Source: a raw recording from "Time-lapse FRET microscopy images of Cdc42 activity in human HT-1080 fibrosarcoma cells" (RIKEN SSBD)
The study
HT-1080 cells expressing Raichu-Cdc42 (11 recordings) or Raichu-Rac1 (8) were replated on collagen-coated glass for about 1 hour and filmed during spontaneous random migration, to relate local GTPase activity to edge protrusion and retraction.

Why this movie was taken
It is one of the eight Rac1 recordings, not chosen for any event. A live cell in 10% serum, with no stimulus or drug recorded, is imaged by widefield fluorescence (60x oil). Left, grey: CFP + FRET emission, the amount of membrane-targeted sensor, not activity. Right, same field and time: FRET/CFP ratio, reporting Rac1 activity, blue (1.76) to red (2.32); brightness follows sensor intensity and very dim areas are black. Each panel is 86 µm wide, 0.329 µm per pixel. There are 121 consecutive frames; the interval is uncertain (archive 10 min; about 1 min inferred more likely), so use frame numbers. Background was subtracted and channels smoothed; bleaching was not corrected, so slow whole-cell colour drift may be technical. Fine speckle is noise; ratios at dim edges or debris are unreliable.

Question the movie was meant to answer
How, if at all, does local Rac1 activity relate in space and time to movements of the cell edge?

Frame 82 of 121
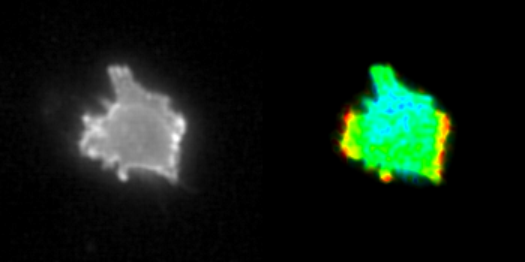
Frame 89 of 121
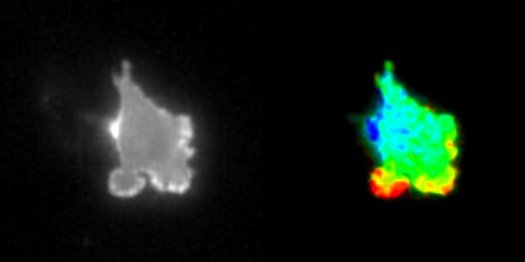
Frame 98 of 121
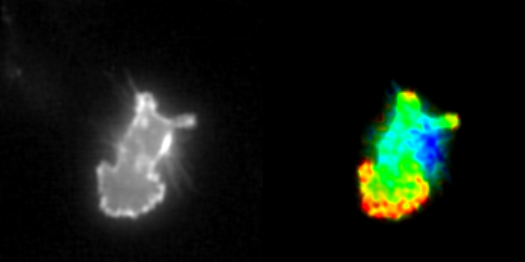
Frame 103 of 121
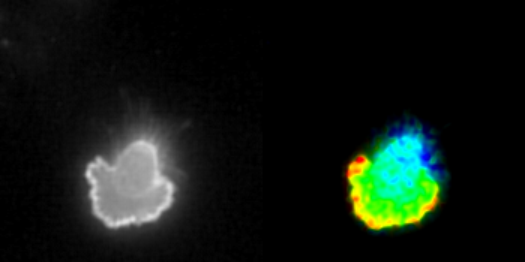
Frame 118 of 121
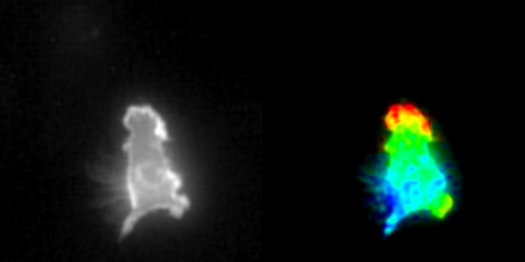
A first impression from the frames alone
A narrow junction separates a uniformly active lobe from the body, and the active zone shrinks to a rim after the junction opens. Frames: by frame 93 the round lobe is high in Rac1 activity across nearly its whole area, with an abrupt step to low activity at the junction. As the junction widens over frames 97-103, activity eases inside and narrows toward the rim. The terminal lamella beyond a narrow neck at frames 26-38 also stays active through its interior. Inference: a neck may limit exchange of active Rac1 or its regulators, making a biochemical compartment by geometry, and widening would let activity dilute. Known physics supports slower exchange through narrow necks, but a thin lobe overlying or abutting the body could also make the step, and lobe age covaries.

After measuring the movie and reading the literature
New lobe's uniform Rac1: mostly size, perhaps junction
In one crawling cancer cell, a small new lobe was high in Rac1 activity through most of its depth and later mainly toward its rim; lobe growth accounts for much of this change, and whether its narrow junction with the body also contributed could not be tested.

The tests that would decide this, exchange across the junction and lobe thickness, cannot be run on widefield ratio movies. What follows concerns one lobe in one cell, with weaker checks on other lobes.

A small round lobe appears at about frame 82 and becomes the cell's broad front by 102. The first reader saw uniformly high Rac1 activity with a sharp step at the junction, retreating to a rim as the junction opened. The lobe is indeed more active than the body, and the interior fraction above 2.15 falls from 100% (87) to 21% (102). But at 93 the step is only 0.09, part of a gradual decline from 0.23 at 87. The active area does not shrink over the claimed opening: it grows from 46 to 231 um2 by frame 100, then falls to 177 at 102. Red clipping hides 31-55% of the outer micrometre at frames 86-93, making the early lobe look more uniform than it was.

Lobe growth therefore explains much of the apparent change: a shallow lobe lies within the active border zone, and a larger one reveals it as a rim. The share of edge excess retained at 4-5 um is about the same at 90-94 and 95-100 (0.63, 0.60). Excess rises with recent growth in 4 of 4 movies.

Several results go against a pure growth account. All 4 un-necked fronts measured in this cell retain less at depth (0.40-0.52), although only one grew comparably. A model of edge distance, age and motion underpredicts the early lobe by about 0.1. Growing narrow-necked lobes in cell08 were still below the body. A second lobe on a stalk also loses its step as its neck widens, making 2 of 2 in this cell.

The junction idea has no firm support elsewhere. Across 158 non-independent lobe-frames, step has no partial relation to neck ratio (-0.04; signs mixed over 4 movies). Raw excess has the predicted sign in 2 of 4 movies, but partial values are -0.34, +0.56, -0.09 and +0.24. One necked lobe in cell05 is half active and half inactive. Here activity also fell at all depths between 94 and 95 with no measurable change in junction width.

Nearest known work, in the same cell line and sensor, already reports Rac1 patches following protrusion; extended Rac1 gradients have been attributed to regulators rather than transport. Only the unexplained early interior excess is left as possibly new. Growth and size are the likelier main cause (about 60%); a material junction effect is possible (about 15%) but untested.

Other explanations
1. Junction limits exchange, as a material contributor: about 15%. For: step falls as neck widens in 2 of 2 lobes followed in this cell (stalk lobe rho -0.83; main lobe); stalk lobe is flat inside (2.13 to 2.09) at frame 26, neck 3.7 um; early-lobe residual and greater depth retention than 4 of 4 un-necked fronts; raw excess-neck relation negative in 2 of 4 movies. Against: partial step-neck correlation near zero and mixed in sign; split necked lobe in cell05; retained share unchanged as the junction opens; activity fell at all depths from 94 to 95 (median at 2-4 um 2.23 to 2.17) with chord ranges overlapping (12.1-15.1 and 11.8-15.4 um). Inference: a 7-14 um opening is a weak obstacle for a lobe of similar width.

2. Thin lobe beside or under a thick body, internal membranes lowering the body's ratio: possible contributor, about 30%, may coexist. For: lobe interior dimmer than body (140 vs 151 at frame 91), ridges suggesting overlap. Against: a terminal lobe of this cell lost its high ratio over frames 35-38 while still spread, though its thickness was not measured.

3. Rac1 lag behind protrusion, leaving newly added membrane active: compatible with the best explanation; reported in these cells.

4. Display ceiling: contributes to the early uniform look, but not to the interior decline after frame 86. Bleaching: whole-cell mean 2.00-2.07 from frame 46 onward in sampled frames, so not the main cause.

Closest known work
PMC2573959 (opened), nearest: HT-1080 with Raichu-Rac1, 1-min imaging. Same: Rac1 patches at growing edges, lagging morphology by 6-8 min. Differs: no interior or neck analysis.

PMC4669460 (opened in part): same cells and sensor, methods matched to this dataset. Same: protrusion precedes activation. Differs: edge-based only.

PMC6240110 (opened): extended Rac1 gradient peaking a few um from the edge, attributed to activators and deactivators and not directly to transport. Differs: micropatterned cells, optogenetics.

PMC4766498 (opened): Rac1 concentrates near the edge on protrusion and switches off there on retraction. Differs: fibroblasts, acute stimuli.

PMC7971540 (opened): models of cell shape and Cdc42; cites a model where two ellipsoids joined by a thin neck keep polarity. Differs: simulation; the cited model was not found.

PMC3365919 and PMC4255500 (abstracts only): neck geometry and diffusion in dendritic spines, with necks of 50-400 nm.

Left as new: only an unexplained excess inside early lobes of one cell, untested as to cause.

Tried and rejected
Correction made on checking: a low whole-cell red share had been taken to exclude saturation; per-lobe counts show clipping of the early rim. The most similar un-necked front alone had been cited; all four are now given. Minimum-chord neck finding failed at frames 89-95; hand-placed ends used, jitter tested. Frames 89, 103, 105 not measured. Sigmoid step widths mostly hit bounds. First age model failed on a missing library. Stalk-lobe neck at frame 30 (1.0 um) is a segmentation error, and the rho of -0.83 includes that frame. Automatic lobes were not checked one by one. Searches: checks.

